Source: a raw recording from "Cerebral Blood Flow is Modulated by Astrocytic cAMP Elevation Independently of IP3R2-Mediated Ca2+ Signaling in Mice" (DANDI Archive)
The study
Astrocytes wrap the brain's blood vessels. The authors ask whether raising astrocyte cAMP changes vessel diameter, and whether this needs calcium release through IP3R2. bPAC, an enzyme that makes cAMP under blue light, is expressed in mouse cortical astrocytes by AAV.

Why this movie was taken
It is one of many awake and anaesthetised recordings; controls, IP3R2 knockouts, startle and whisker stimulation serve as comparisons. Here: awake female bPAC mouse, 12 weeks, somatosensory cortex from above, one-photon macroscope. The file lists an Itpr2 (IP3R2) mutant strain; whether this animal is a knockout is not stated. Albumin-mScarlet labels plasma, so vessels are bright; astrocytes and cAMP are not shown. Left: fluorescence. Right: smoothed change from the first 14 s (grey none, white +5%, black -5%). Bright lines along both walls mean widening, dark lines narrowing; one of each means movement. Blue light: 14.2-15.2 s; its leak can dim all vessels. Clip 0-89.4 s, 0.6 s per frame (three raw frames averaged), an excerpt of a longer recording. Sideways shifts and broad brightness changes were corrected; slow, even brightening can come from background bleaching. Scale not recorded.

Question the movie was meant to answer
Does the width of surface vessels change after the light pulse, and if so which vessels, when and in which direction?

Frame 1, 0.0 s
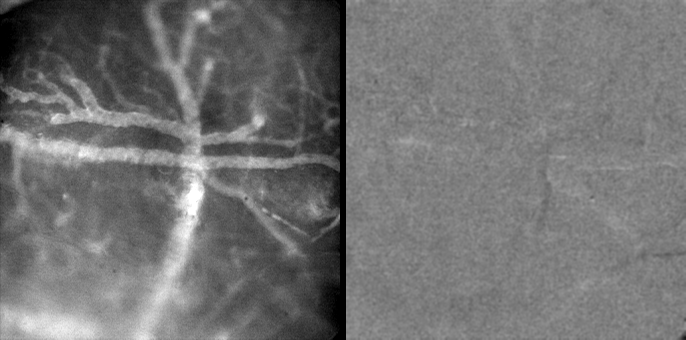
The pial vessels on the surface of somatosensory cortex are at rest here, before the light pulse. Albumin-mScarlet fills the plasma, so each bright band is a vessel's lumen and its edges mark the inner wall. A thick trunk takes in side branches and is crossed by a long vessel of fairly even calibre that continues on both sides. Arterioles commonly pass over veins, so the trunk is probably a vein and the crossing vessel an artery, but no marker here confirms this. Some branches end in bright spots, probably where they turn into the cortex.

Arterial smooth muscle sets diameter by holding partial tone; veins have little muscle and follow pressure and volume more passively. Unseen astrocytes wrap penetrating vessels and capillaries with endfeet and line the brain surface under the pial vessels. The light pulse at 14.2 s should make bPAC raise their cAMP, testing whether that signal alone alters tone, and whether IP3R2 matters.

For now calibre is near its baseline average: the change map is almost uniformly grey. Faint bright streaks along the crossing vessel and a faint dark line beside the trunk are not clearly matched on opposite walls, so they fit small movements or spontaneous tone fluctuations in an awake mouse.

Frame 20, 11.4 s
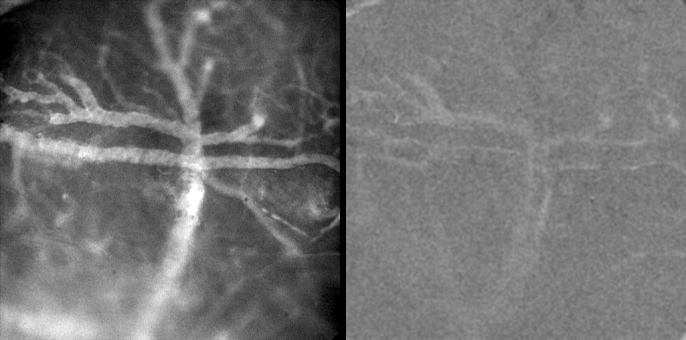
The vessels are swinging on their own: no light has been given, so nothing here can be a bPAC response. The crossing vessel, the probable artery, and the oblique branch beside the crossing point widen and narrow together every 2-5 s by about 3%: wider near 1, 3.6 and 6.0 s, narrower near 2.4 and 8.4 s. Such shared timing in separate segments fits spontaneous changes in smooth muscle tone (vasomotion or passing arousal) rather than background flicker.

The largest swing comes at 10.8 s, when bright lines run along both walls of the crossing vessel on each side of the trunk and the oblique branch brightens with them, a widening of about 5%. By 11.4 s most of this has gone, and the trunk and its branches brighten instead. That order would suit blood from the dilated arteries filling the probable vein, although a body movement, a pressure rise or a slight focus shift could add, and behaviour is not shown. This sets the bar: a light response must be larger, more sustained or more vessel-selective than these pre-pulse swings.

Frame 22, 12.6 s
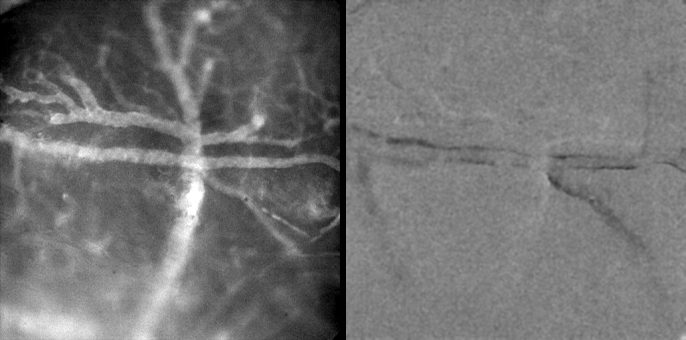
The arteries are constricting on their own, well before the light pulse at 14.2 s. At 12.0 s dark lines appear on the crossing vessel and on the oblique branch beside the crossing point. By 12.6 s they have deepened along both walls of the crossing vessel, on both sides of the trunk, which means narrowing rather than sideways movement. The oblique branch darkens across its whole width, as a thinner tube holding less plasma would, and two fine side vessels darken weakly.

The trunk and its tributaries show no matching narrowing, and their faint brightening mostly fades. This selectivity strengthens the reading of artery versus vein and argues against focus or illumination as the main cause.

Smooth muscle is probably contracting across the arterial tree. Arousal or a small movement, acting through noradrenergic input, could drive this within about a second, as could a strong vasomotion swing or a myogenic reaction to a pressure rise. The light response may therefore start from already raised tone.

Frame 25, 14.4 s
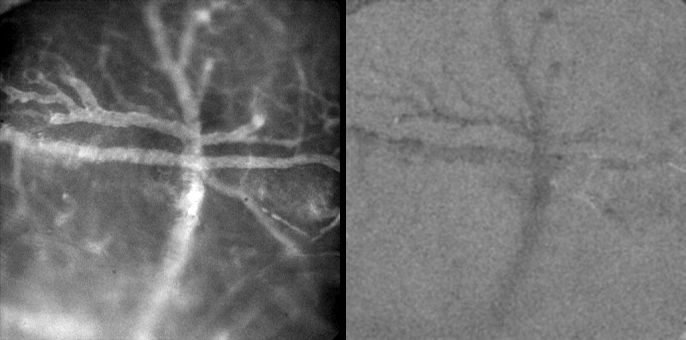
The arteries have only begun to relax when the light arrives, so the pulse lands on raised but falling tone. The oblique branch recovers first, and its origin is nearly grey by 13.2 s. The crossing vessel lags: at 13.8 s it still has dark lines on both walls before the trunk and is about 3-5% narrower than its baseline, against about 7% at the peak. Smooth muscle probably contracted for one to two seconds and is now letting go, as in a vasomotion swing or a passing arousal. Some widening after light onset could therefore simply complete this recovery.

At 14.4 s, with the blue light on, the probable vein trunk and its tributaries dim across their full width, with weaker, patchy dimming on the crossing vessel. A muscle-poor vein would hardly constrict within 0.2 s, and narrowing should darken the walls rather than the whole lumen, so this is most likely light leak. bPAC should now be making cAMP in astrocytes, but no calibre response can be read yet; paired wall lines after the light ends at 15.2 s would be the real test.

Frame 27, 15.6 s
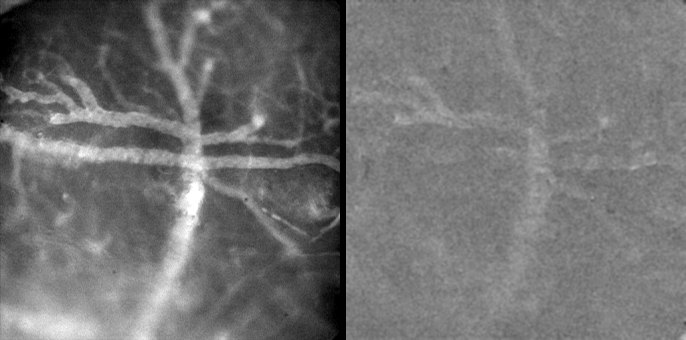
The probable arteries widen slightly near the end of the pulse, but do not hold it. At 15.0 s the crossing vessel has fine bright lines along both walls on each side of the trunk, so it dilates briefly rather than only shifting. The oblique branch brightens mainly along one edge, so movement may contribute there. By 15.6 s most of these lines have faded, leaving weak traces beyond the crossing.

Smooth muscle may have relaxed for a moment, as in vasomotion or a visual startle. bPAC may already be making cAMP, but a relay from astrocyte to muscle would probably take longer, and this change is too brief to separate from pre-pulse swings.

The trunk and its tributaries, still partly dim at 15.0 s, turn faintly brighter across their width by 15.6 s. Loss of the light leak explains the end of dimming; the overshoot resembles 11.4 s and could be venous filling or focus, without clear wall widening.

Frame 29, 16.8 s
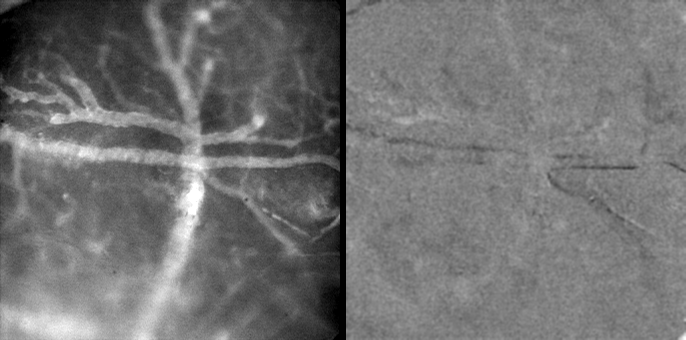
The probable arteries reverse from their brief widening into constriction, starting about a second after the light ends. By 16.2 s dark lines run along both walls of the crossing vessel on each side of the trunk. By 16.8 s they are sharper beyond the crossing, where one wall is much darker than the other, so smooth muscle is probably contracting while the vessel also shifts slightly. The oblique branch is less clear: one edge is dark, but a fine bright line borders it farther out, so movement contributes there. A fine side vessel also darkens weakly. The trunk's faint brightening fades without wall narrowing, so the change again favours arteries.

The onset, about 2 s after the light began, could suit an astrocyte signal, but a startle to the light acting through noradrenergic input would fit too. The spontaneous constriction at 12.6 s looked much like this and soon relaxed, so persistence is now the useful test.

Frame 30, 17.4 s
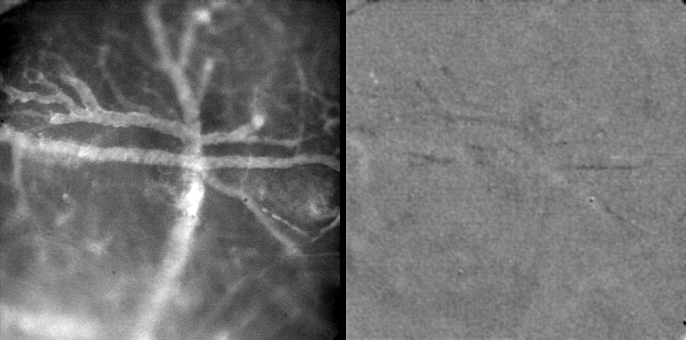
The constriction of the probable arteries is already letting go, about two seconds after the light ended. The crossing vessel is now only about 2% narrower than its baseline, against 5-7% at 16.8 s. The long dark line on one of its walls has largely gone on the side before the trunk, leaving a shorter dark stretch mainly on the opposite wall. Beyond the crossing, one wall keeps a weaker dark line, and the oblique branch is nearly back to grey, apart from a faint trace. With so little narrowing left, a slight shift of the vessel explains much of this unevenness.

Smooth muscle has probably relaxed most of the way to its resting tone. The episode lasted about as long as the spontaneous constriction before the pulse, so vasomotion or a brief startle explains it as well as bPAC does. The trunk shows no clear calibre change. A slower astrocyte effect remains possible, since cAMP could outlast the light.

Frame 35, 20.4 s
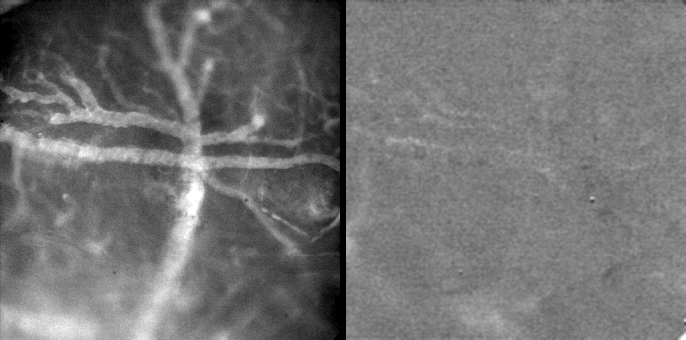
The probable arteries swing from near-resting tone into a modest dilation, then relax most of the way back. By 18.6 s a bright line marks one wall of the crossing vessel before the trunk, with a fainter band on the opposite wall. By 19.2-19.8 s the line is longer, and beyond the trunk the opposite wall brightens where it was dark at 17.4 s. No strong dark partner accompanies these lines, so slight widening fits better than a simple shift, though the uneven walls suggest some movement. The oblique branch brightens along one edge near its origin with darkening beside it, so displacement probably contributes there.

By 20.4 s only a short stretch on the crossing vessel remains clear. The trunk shows at most faint dimming around 18.0-18.6 s and no clear widening, so the change again favours arteries.

Smooth muscle probably relaxed for about two seconds, as a rebound from the earlier constriction, as vasomotion, or after arousal. A bPAC contribution is possible, but the dilation is not sustained so far.

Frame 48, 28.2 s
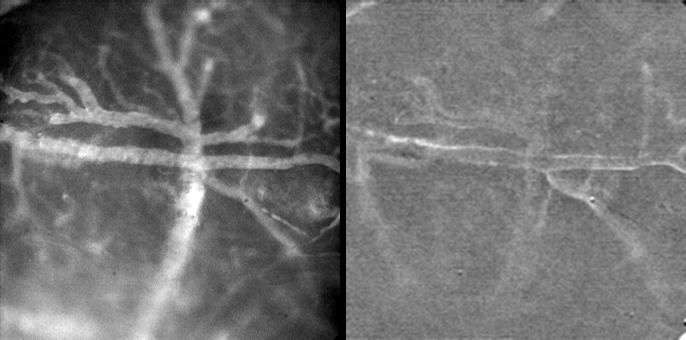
The probable arteries now dilate together, more strongly and extensively than in any earlier swing. Widening reaches about 7% by 25.8 s, halves at 27.0 s and returns stronger, to about 10%, by 28.2 s, 14 s after the light began. Beyond the trunk, the crossing vessel has paired bright wall lines, so its lumen is widening; before the trunk, one wall is much brighter, so a small displacement is probably added. The oblique branch brightens along its length and across much of its width, and several fine side vessels follow. The trunk brightens faintly with one clearer edge; any widening is too small to be sure of.

Smooth muscle is probably relaxing across the arterial tree. A delayed cAMP effect from astrocytes fits, but so does arousal or movement; the dip at 27.0 s suggests vasomotion is superimposed.

Earlier, from 21.0 s, a fine vessel near the oblique branch's end darkened, most strongly at 21.6-22.2 s. The stretch nearer the branch cleared by about 24 s and the far end only by about 25 s, as a moving column of red cells displacing the plasma would do, although local narrowing cannot be excluded.

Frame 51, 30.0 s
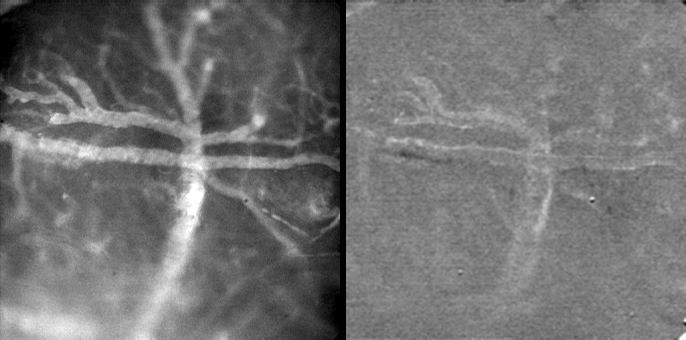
The probable arteries peak and then let go, while the probable vein swells behind them. The crossing vessel is widest at 28.8 s, about 12-13% above baseline, holds about 10% at 29.4 s and drops to about 4% by 30.0 s. By then the oblique branch has lost nearly all of its brightening. Before the trunk, one bright wall remains with a dark patch on the opposite side, so some displacement persists.

Past the crossing, the thicker part of the trunk widens by about 4-6% at 29.4-30.0 s. Just past the crossing one wall dominates, but farther along both walls brighten, so a sideways shift alone cannot explain it. The tributary beside the crossing vessel brightens too. The lag of about a second behind the arteries suggests blood from them is passively filling and slightly distending the vein, although focus or a change in plasma content could add to the brightening.

Arterial smooth muscle has probably regained most of its tone within about a second. Such a fast release fits vasomotion or arousal better than a steady cAMP-driven relaxation, but a slower bPAC effect beneath these swings remains possible.

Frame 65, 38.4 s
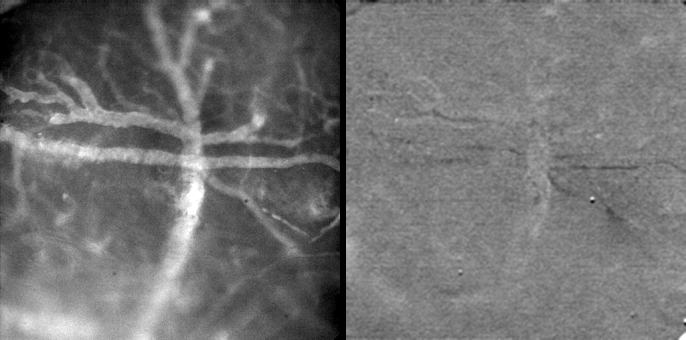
The probable arteries return to baseline and then dip below it twice, ending in a renewed constriction about 24 s after the light began. The crossing vessel has lost its bright wall lines by 31.2 s. At 32.4-34.2 s it is about 2-3% narrower, with a thin dark line beyond the trunk, while part of the oblique branch darkens. Both largely recover by 35.4-37.2 s. By 38.4 s dark lines reappear on both walls of the crossing vessel, on each side of the trunk, a narrowing of about 5%, and the oblique branch darkens along much of its length, so its smooth muscle is probably contracting again.

The probable vein does not follow these dips. The tributary's brightening is nearly gone by 31.2 s, as draining of extra blood would look, but the trunk loses only part of its own and keeps one bright wall. It stays about 2-4% wider than baseline, so it empties more slowly than the arteries close; slow drift in focus or background could contribute to this remainder.

Dips separated by recovery fit vasomotion or arousal; a delayed cAMP contribution is possible, but no sustained arterial dilation remains.

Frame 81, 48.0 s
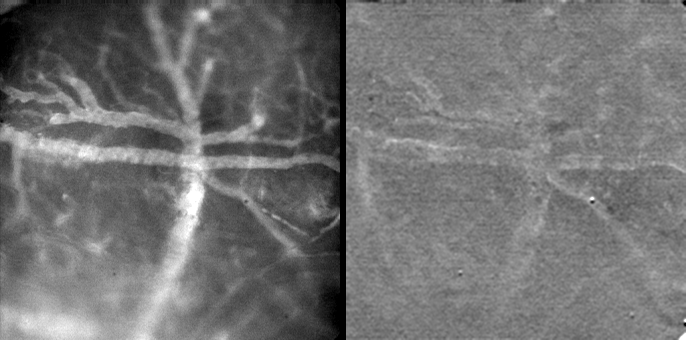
The probable arteries keep a weak, fluctuating constriction until about 44 s, then swing into a second broad dilation by 48.0 s, about 34 s after the light began. The crossing vessel and oblique branch come back to baseline together at 39.6 s, narrow again by about 4-5% at 40.8 s, ease at 42.0 s and narrow once more at 43.2-43.8 s, so these are repeated short contractions rather than one held tone. A slight widening at 45.0 s, mainly before the trunk, fades by 46.2 s. By 48.0 s the crossing vessel is about 5-6% wider, with bright wall lines on each side of the trunk, uneven before it, so a small shift may add. The oblique branch brightens along its length, and a side vessel far from the trunk follows.

The trunk brightens across its width at 40.2 s and again at 43.2 s, each about a step after the arteries ease, without clear paired widening. At 40.2 s a blurred streak also flashes in the tissue, so movement or focus may contribute.

Smooth muscle is probably relaxing across the arterial tree again. Repeated dilation and constriction favours vasomotion or arousal; slow cAMP modulation of these swings remains possible.

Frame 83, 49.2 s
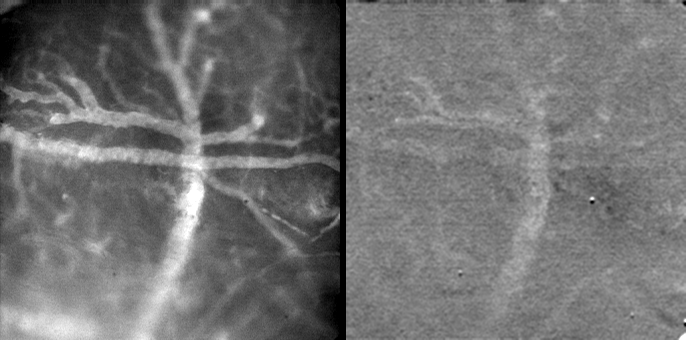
The probable arteries drop their second dilation within about a second, while the probable vein and its tributaries brighten. At 48.6 s the oblique branch is already fading and the crossing vessel beyond the trunk keeps mainly one bright wall; by 49.2 s the crossing vessel is at baseline and the oblique branch slightly narrower, so arterial smooth muscle has probably regained tone. The trunk strengthens over the same steps and is now bright across its width, through the crossing and into the branched tributary.

The artery-then-vein order repeats what happened near 30 s. This time the trunk lacks bright lines along both walls, so widening is not shown: the vein may be carrying more plasma, or be slightly deeper as blood from the dilated arteries drains into it. A focus change is less likely to spare the arteries, though it could add.

Such a quick release again fits vasomotion or arousal better than sustained bPAC-driven relaxation.

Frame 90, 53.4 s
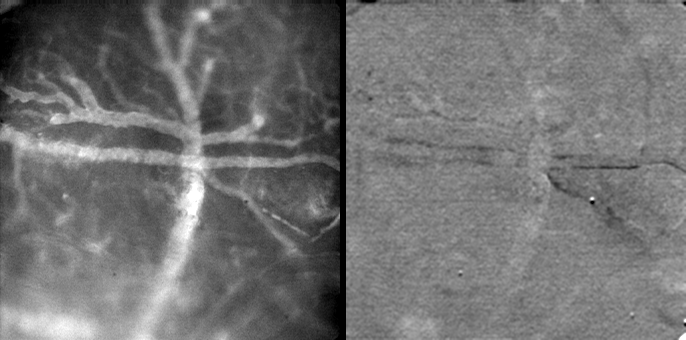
The probable arteries overshoot from their second dilation into constriction, in two steps, the second deeper by 53.4 s, about 39 s after the light began. At 49.8 s the oblique branch darkens from its origin outward and thin dark lines appear on the crossing vessel. Both ease by 51.6-52.2 s, then return. By 53.4 s the crossing vessel has dark lines along both walls before the trunk. Beyond it, one wall is much darker, with a shorter partner near the trunk, so narrowing is probably joined by a slight shift. The oblique branch darkens along most of its length, so smooth muscle is probably contracting across these arteries.

The probable vein loses most of its brightening by 51.6 s, as draining of extra blood would look, and regains only a faint trace with one bright edge.

Constriction also followed the first dilation, again in steps, which favours vasomotion or arousal; a late bPAC contribution to raised tone cannot be excluded.

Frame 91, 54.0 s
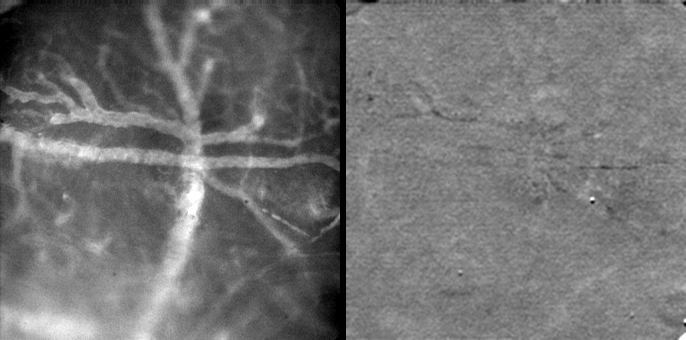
The probable arteries release about half of the second, deeper constriction within 0.6 s, so this step is being let go as quickly as the swings before it. By 54.0 s the oblique branch has lost nearly all of its darkening near its origin, and the crossing vessel's paired dark lines before the trunk are almost gone. Beyond the trunk the vessel is still about 4% narrower, and one wall keeps a thinner dark line with only a faint short partner near the trunk, so a small shift may add to the remaining narrowing.

Smooth muscle is probably relaxing toward resting tone, but has not reached it everywhere. So rapid a release across several arteries fits vasomotion or passing arousal; a tonic constriction driven by lasting astrocyte cAMP should have held longer.

The probable vein trunk loses its last faint brightening, so it is near baseline too. The branched tributary now has a sharper dark line along part of one wall with faint brightening nearby, more like local displacement than venous narrowing.

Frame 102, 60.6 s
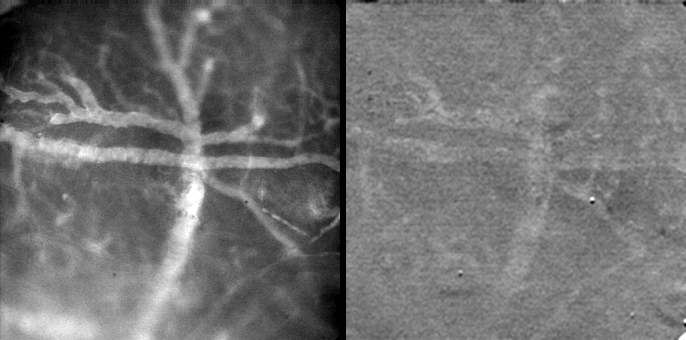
The probable arteries rebound into a brief dilation, constrict once more for about two seconds and end slightly wide at 60.6 s, about 46 s after the light began. At 54.6 s the crossing vessel before the trunk has a bright wall line and the oblique branch brightens, a widening of about 4% that is almost gone by 55.2 s. From 55.8 to 57.6 s both are about 3-5% narrower, with dark lines on the crossing vessel and the oblique branch dark from its origin. They recover by 58.8 s, so smooth muscle probably contracted and released.

The crossing vessel before the trunk widens slightly from 59.4 s and the oblique branch by 60.0 s, together about 3% by 60.6 s, without crisp paired lines. The trunk follows a step later, brightening from 60.0 s with the branched tributary; it also brightened at 55.2-55.8 s, after the dilation at 54.6 s. This order suits venous filling, although a pressure rise or a focus shift could contribute.

Continued swings around baseline fit vasomotion or arousal; no sustained bPAC effect has emerged.

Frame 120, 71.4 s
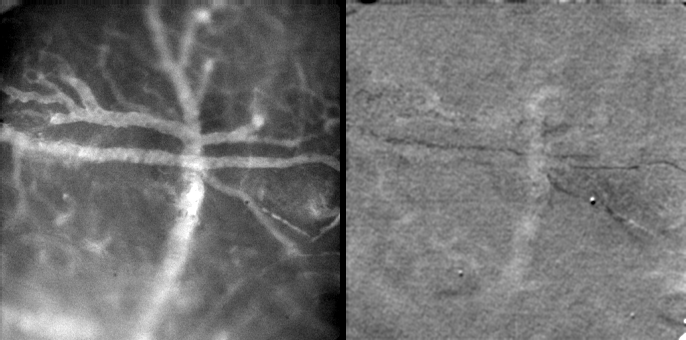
The probable arteries keep cycling through short constrictions and narrow most by 71.4 s, about 57 s after the light began. The slight widening at 60.6 s has reversed to about 4% narrowing at 61.8 s, while the trunk is brightest at 61.2 s, a step behind the arteries. They rest near baseline at 63-66 s, then narrow by about 4% at 66.6-67.2 s and again at 68.4 s, each easing within about a second. By 71.4 s the narrowing reaches about 6%: the crossing vessel has a long dark line on one wall before the trunk; beyond it the opposite wall darkens, with a short partner near the trunk, and no bright partner lines balance these. The oblique branch darkens from its origin; farther out, a fine neighbouring structure makes its narrowing hard to judge.

The trunk brightens across its width at 70.8-71.4 s as the arteries narrow, without clear wall widening. The arteries had briefly returned to baseline at 69.6 s, so this may be delayed filling from that relaxation; movement or arousal that raises venous volume could also contribute. Such repeated, brief contractions do not suggest a steady bPAC effect.

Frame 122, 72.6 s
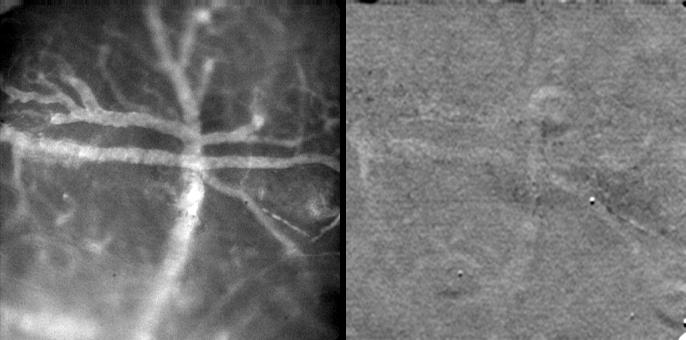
The probable arteries release this constriction within about 1.2 s, ending close to baseline. By 72.0 s the crossing vessel's dark wall lines have thinned on both sides of the trunk and the oblique branch's origin is nearly grey. By 72.6 s the lines are gone, and faint brightening covers the crossing vessel before the trunk and the proximal oblique branch. This is too diffuse, without crisp paired walls, to call a dilation. Arterial smooth muscle has probably relaxed.

The trunk is still bright at 72.0 s and fades mostly by 72.6 s, about a second after the arteries were narrowest. Less blood passing through the narrowed arteries would let the vein empty with such a delay; a passing movement or arousal that affected both vessel types would also fit, and focus could contribute to the venous part.

The short event again gives no sign of sustained bPAC-driven tone.

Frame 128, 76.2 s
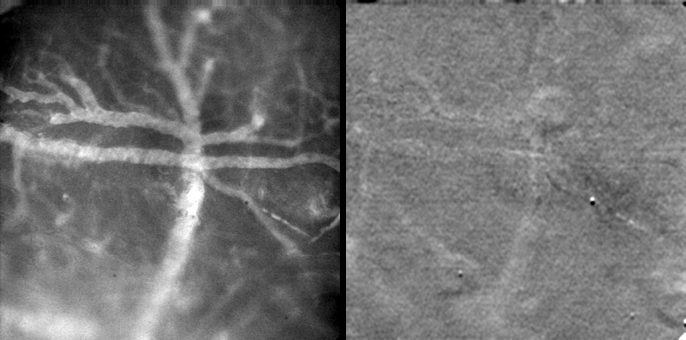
The probable arteries rebound from the last constriction into a third broad dilation, about 60 s after the light began, then lose it within about a second. The crossing vessel and the oblique branch widen together, by about 4% at 73.8 s. At 74.4-75.0 s the crossing vessel is about 8-9% wider, with bright wall lines on each side of the trunk, one wall stronger before the trunk and the opposite one beyond it, so a small shift probably adds to real widening. A fine vessel near the oblique branch's end brightens too, so smooth muscle is probably relaxing across the arterial tree. By 76.2 s only a short wall line remains near the crossing, and a thin dark line edges the oblique branch's origin.

The trunk brightens from 75.0 s and stays bright as the arteries let go, joined faintly by its branched tributary. This artery-then-vein sequence fits passive venous filling, though paired wall widening is absent here. Recurrence and quick release favour vasomotion or arousal over sustained bPAC-driven relaxation.

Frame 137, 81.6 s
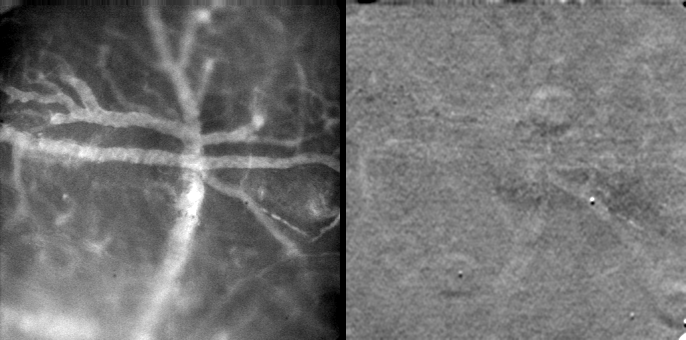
The probable arteries keep swinging in short, shallow cycles, about 65 s after the light began. At 78.6-79.2 s the crossing vessel carries faint bright wall lines on each side of the trunk, about 3-4% wider, and the oblique branch brightens slightly, so smooth muscle probably relaxes a little. By 80.4 s a dark line edges the proximal oblique branch and a thinner one marks the crossing vessel beyond the trunk, a contraction of about 3% with some shift. By 81.6 s the oblique branch is brighter along its length and the crossing vessel beyond the trunk has widened again by about 3%, while the part before the trunk is only back at baseline.

The trunk brightens from 79.2 s, stays bright through the arterial reversal and fades by 81.6 s. This again fits passive venous filling, without proven widening.

A fine vessel near the oblique branch's end darkens from 76.8 s, much as at 21.6 s, most strongly at 77.4-78.0 s. The stretch nearer the branch clears by 79.2 s and the far end last, by about 80 s, so a column of red cells probably displaces its plasma as it moves along, though local narrowing is possible. Nothing here indicates a sustained bPAC effect.

